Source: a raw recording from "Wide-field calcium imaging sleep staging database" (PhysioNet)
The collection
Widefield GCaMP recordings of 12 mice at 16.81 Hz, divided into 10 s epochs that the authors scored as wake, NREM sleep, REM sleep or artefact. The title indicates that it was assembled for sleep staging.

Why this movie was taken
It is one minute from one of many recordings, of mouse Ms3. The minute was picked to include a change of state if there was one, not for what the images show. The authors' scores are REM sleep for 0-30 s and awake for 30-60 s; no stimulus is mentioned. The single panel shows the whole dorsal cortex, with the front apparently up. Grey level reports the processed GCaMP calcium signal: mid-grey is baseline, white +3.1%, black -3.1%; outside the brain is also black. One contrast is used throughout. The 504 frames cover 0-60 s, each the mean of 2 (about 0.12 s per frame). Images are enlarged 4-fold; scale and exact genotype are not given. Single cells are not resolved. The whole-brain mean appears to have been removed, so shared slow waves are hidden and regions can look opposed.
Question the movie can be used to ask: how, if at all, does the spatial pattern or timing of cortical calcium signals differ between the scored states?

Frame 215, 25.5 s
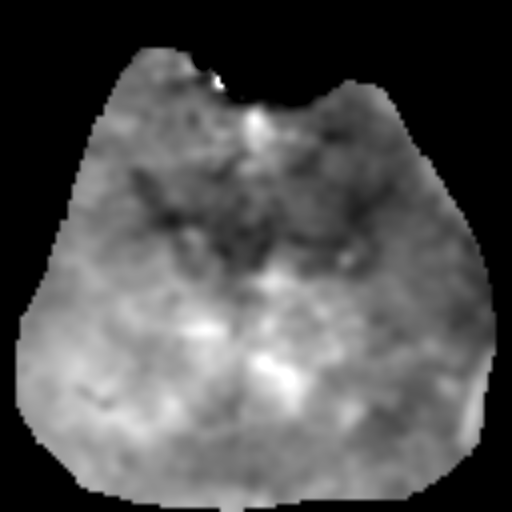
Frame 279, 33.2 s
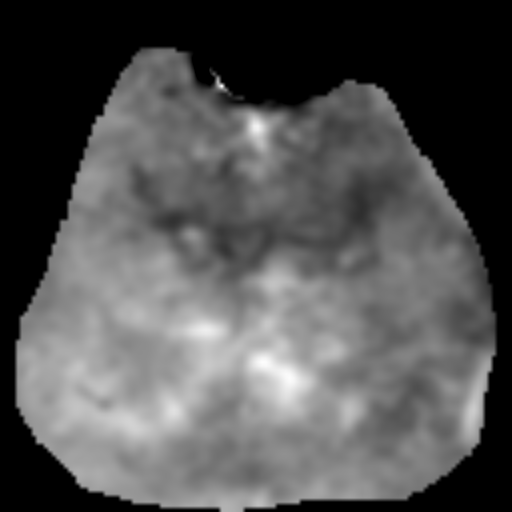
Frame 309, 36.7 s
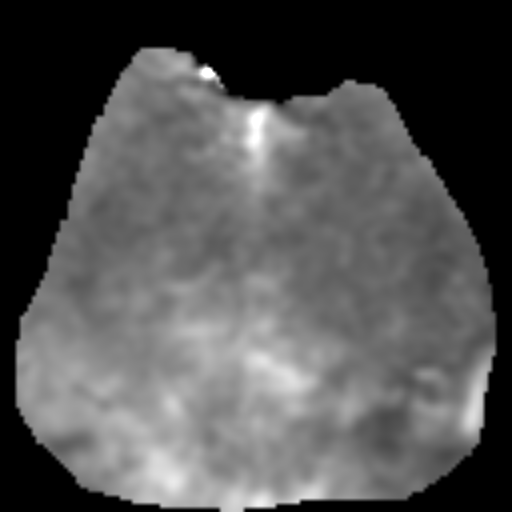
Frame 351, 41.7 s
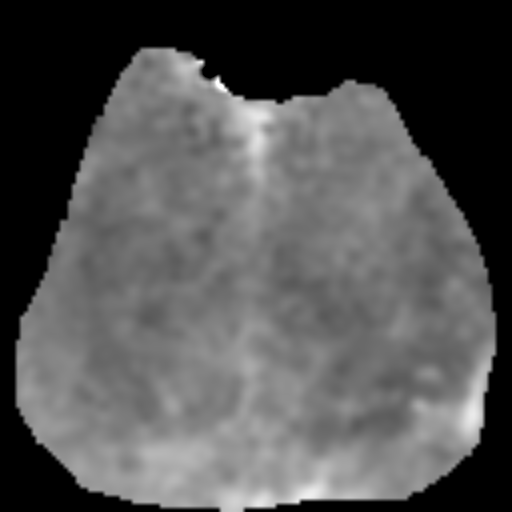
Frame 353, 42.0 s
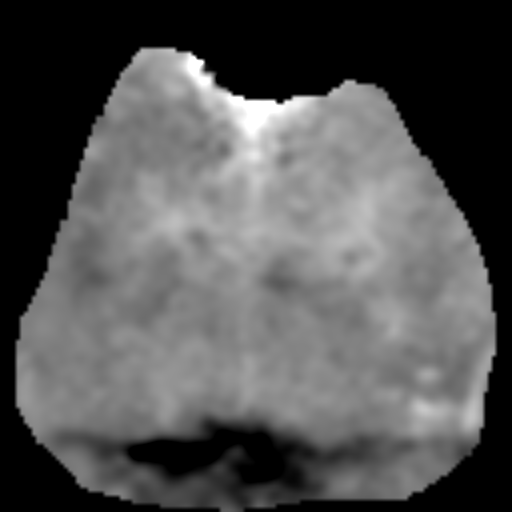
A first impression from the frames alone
Fine posterior streaks reverse sign between REM and late waking, and the sign does not fit simple uncorrected blood absorption. Seen: the streak lateral to the midline in one hemisphere and the oblique streak in the other are the brightest parts of the REM map (25.5 s) and become dark lines in the same places by 58-60 s. The two streaks are not mirror images of each other, which suits surface vessels better than paired cortical areas. Another thin branching line in posterolateral cortex is dark throughout REM and is lost as the map flattens after 36 s, so vessel-like lines of opposite polarity share the same state change. Established: more blood absorbs light and lowers fluorescence, and arterioles dilated in REM constrict on waking [PMC7758068]. Inference: simple uncorrected absorption would make vessels dark in REM and brighter in waking, the opposite of the streaks. The streaks therefore suggest over-correction for haemoglobin, a self-average baseline or mean-removal effect, or real firing beside vessels; the oppositely signed line may be a different vessel class. This affects how much of the REM and wake maps is neuronal.

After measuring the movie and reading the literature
Posterior streak flip mostly depends on chosen zero
In one mouse, fine bright streaks over the back of the cortex in REM sleep turned dark after waking in two of two recorded minutes, lastingly in one and briefly in the other, but the whole fine posterior pattern did the same and its sign depends on a zero set by processing, so the flip is not evidence about blood vessels.

Untested first: nothing available shows where vessels lie, what the uncorrected signal did, or how baseline and haemoglobin correction were done. The origin of the fine texture stays open.

Seen: two fine streaks over medial posterior cortex are about 1.3-1.4% above their surroundings in REM and about 0.5% below them in the last five seconds of waking. A thin left posterolateral line goes the other way relative to its neighbours, but in absolute terms it shares their sign: positive in REM, negative late, only weaker. So the lines are not of opposite polarity.

The streaks are not special. The whole posterior fine texture reverses, far beyond a shifted-map null. One map explains 81% of fine variance and follows the broad map with no lag. A fading map becomes its own negative when it passes zero, and here zero comes from processing: the global mean is removed and a long-recording baseline is likely (inferred). Taking late waking as zero leaves fading without reversal; taking 40-44 s enlarges it. The processing, rather than the display or frame averaging, could thus have produced the sign.

Counts: the same map and a reversal appear in 2 of 2 REM-to-wake minutes of this mouse, but in the second the sign returns to the REM sign while still awake. Neither of two Ms7 movies with REM then waking shows it. Overall, 1 of 5 other movies repeats it. The claim is limited to one mouse.

A measurement against the simplest account: if streaks were only high-gain spots, they would follow quick changes in their surround as strongly as the state change. They follow with slope 1.3-1.5, while REM means differ 2.2-fold. A slow streak-specific part remains. It fits vascular over-correction, since arterioles dilate in REM and constrict on waking, but also slow neuronal change or a small brain shift, for which fits give offsets of 1-1.5 downsampled pixels. Against slow blood volume as the whole cause, frame-to-frame changes carry the same texture in REM and waking (74% and 70%, null at most 12%).

The reader's interpretation is partly supported: a baseline or mean-removal effect was among the listed options, and over-correction is not excluded. The argument from sign against simple absorption fails, because zero is arbitrary.

Nearest is PMC9653484, which reports the broad REM map, uses the recording mean as baseline and masks vessels. What remains new is a caution: with these files, compare states by differences, not by sign.

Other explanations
1. Haemoglobin over-correction at vessels, as source of the slow streak-specific part (about 30%; as source of the whole texture about 10%). For: line-like shapes; arterioles dilate by about 50% in REM and constrict quickly on waking (PMC7758068); slow excess in both Ms3 REM minutes. Against: texture also carried by 0.12 s changes and by within-state fluctuations (r 0.70 and 0.73; null maximum 0.31-0.34); no lag; no streak brightening in the one NREM epoch of Ms3_fc1, a weak test with a different recording's zero.
2. Local neuronal firing (about 25%). For: zero lag, fast component; posterior/retrosplenial REM activation is published (PMC9653484). Against: not mirror-symmetric (r -0.14 to +0.11), though the broad REM map is equally asymmetric (-0.14 to -0.01), so this does not discriminate.
3. Brain position or focus shift (about 20%). For: motion could also make fast changes; the late-wake map fits best 1.5 downsampled pixels off (r -0.69 against -0.64), and the 36-40 s map about 1 pixel the other way. Against: offsets are small and the map is steady through 34 s of REM.
4. A different vessel class for the dark line: unnecessary, its absolute sign is that of its surround.
5. Simple uncorrected absorption: cannot be excluded by sign, since the global mean is removed and zero is arbitrary.

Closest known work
Nearest: PMC9653484 (opened): cortex-wide calcium imaging in sleeping mice; visual and retrosplenial cortex more active and motor cortex suppressed in REM. Same: broad posterior-up, anterior-down REM map. It uses the whole-recording mean as baseline, removes the global signal and masks large vessels as artefacts. Differs: passages read do not describe reversing streaks. Left as new: only a technical caution about sign and fine texture in this database.
PMC7758068 (opened): arteriole dilation in REM, rapid constriction on waking; no calcium maps in passages read.
PMC12119086 (opened): GFP changes from vessel occlusion comparable to sensor signals, regionally uneven, sometimes vessel-shaped; locomotion and visual or light stimuli in the passages read, not REM.
PMC13408869 (opened): REM blood-volume rise starting in retrosplenial cortex; fluorescence falls, vessels cast shadows. Same region and state, uncorrected sign opposite to this map.
PMC7647397 (search result only): sources and scattering of widefield fluorescence.

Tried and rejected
Vessel map from pixel noise: correlates weakly with the streak map (0.13, 0.02, -0.18) and is poorly reproducible (0.30, 0.16), so vessels were not located. Extra fast noise at streaks in REM in Ms3_fc11 was seen by eye only; spectra gave no consistent pulsation peak. Lag: none. Mirror symmetry: uninformative. Constant gain as a complete account, which matching mean ratios in a check had suggested: rejected by within-state slopes. Second mouse: reversal absent. A check failed halfway and was rerun.

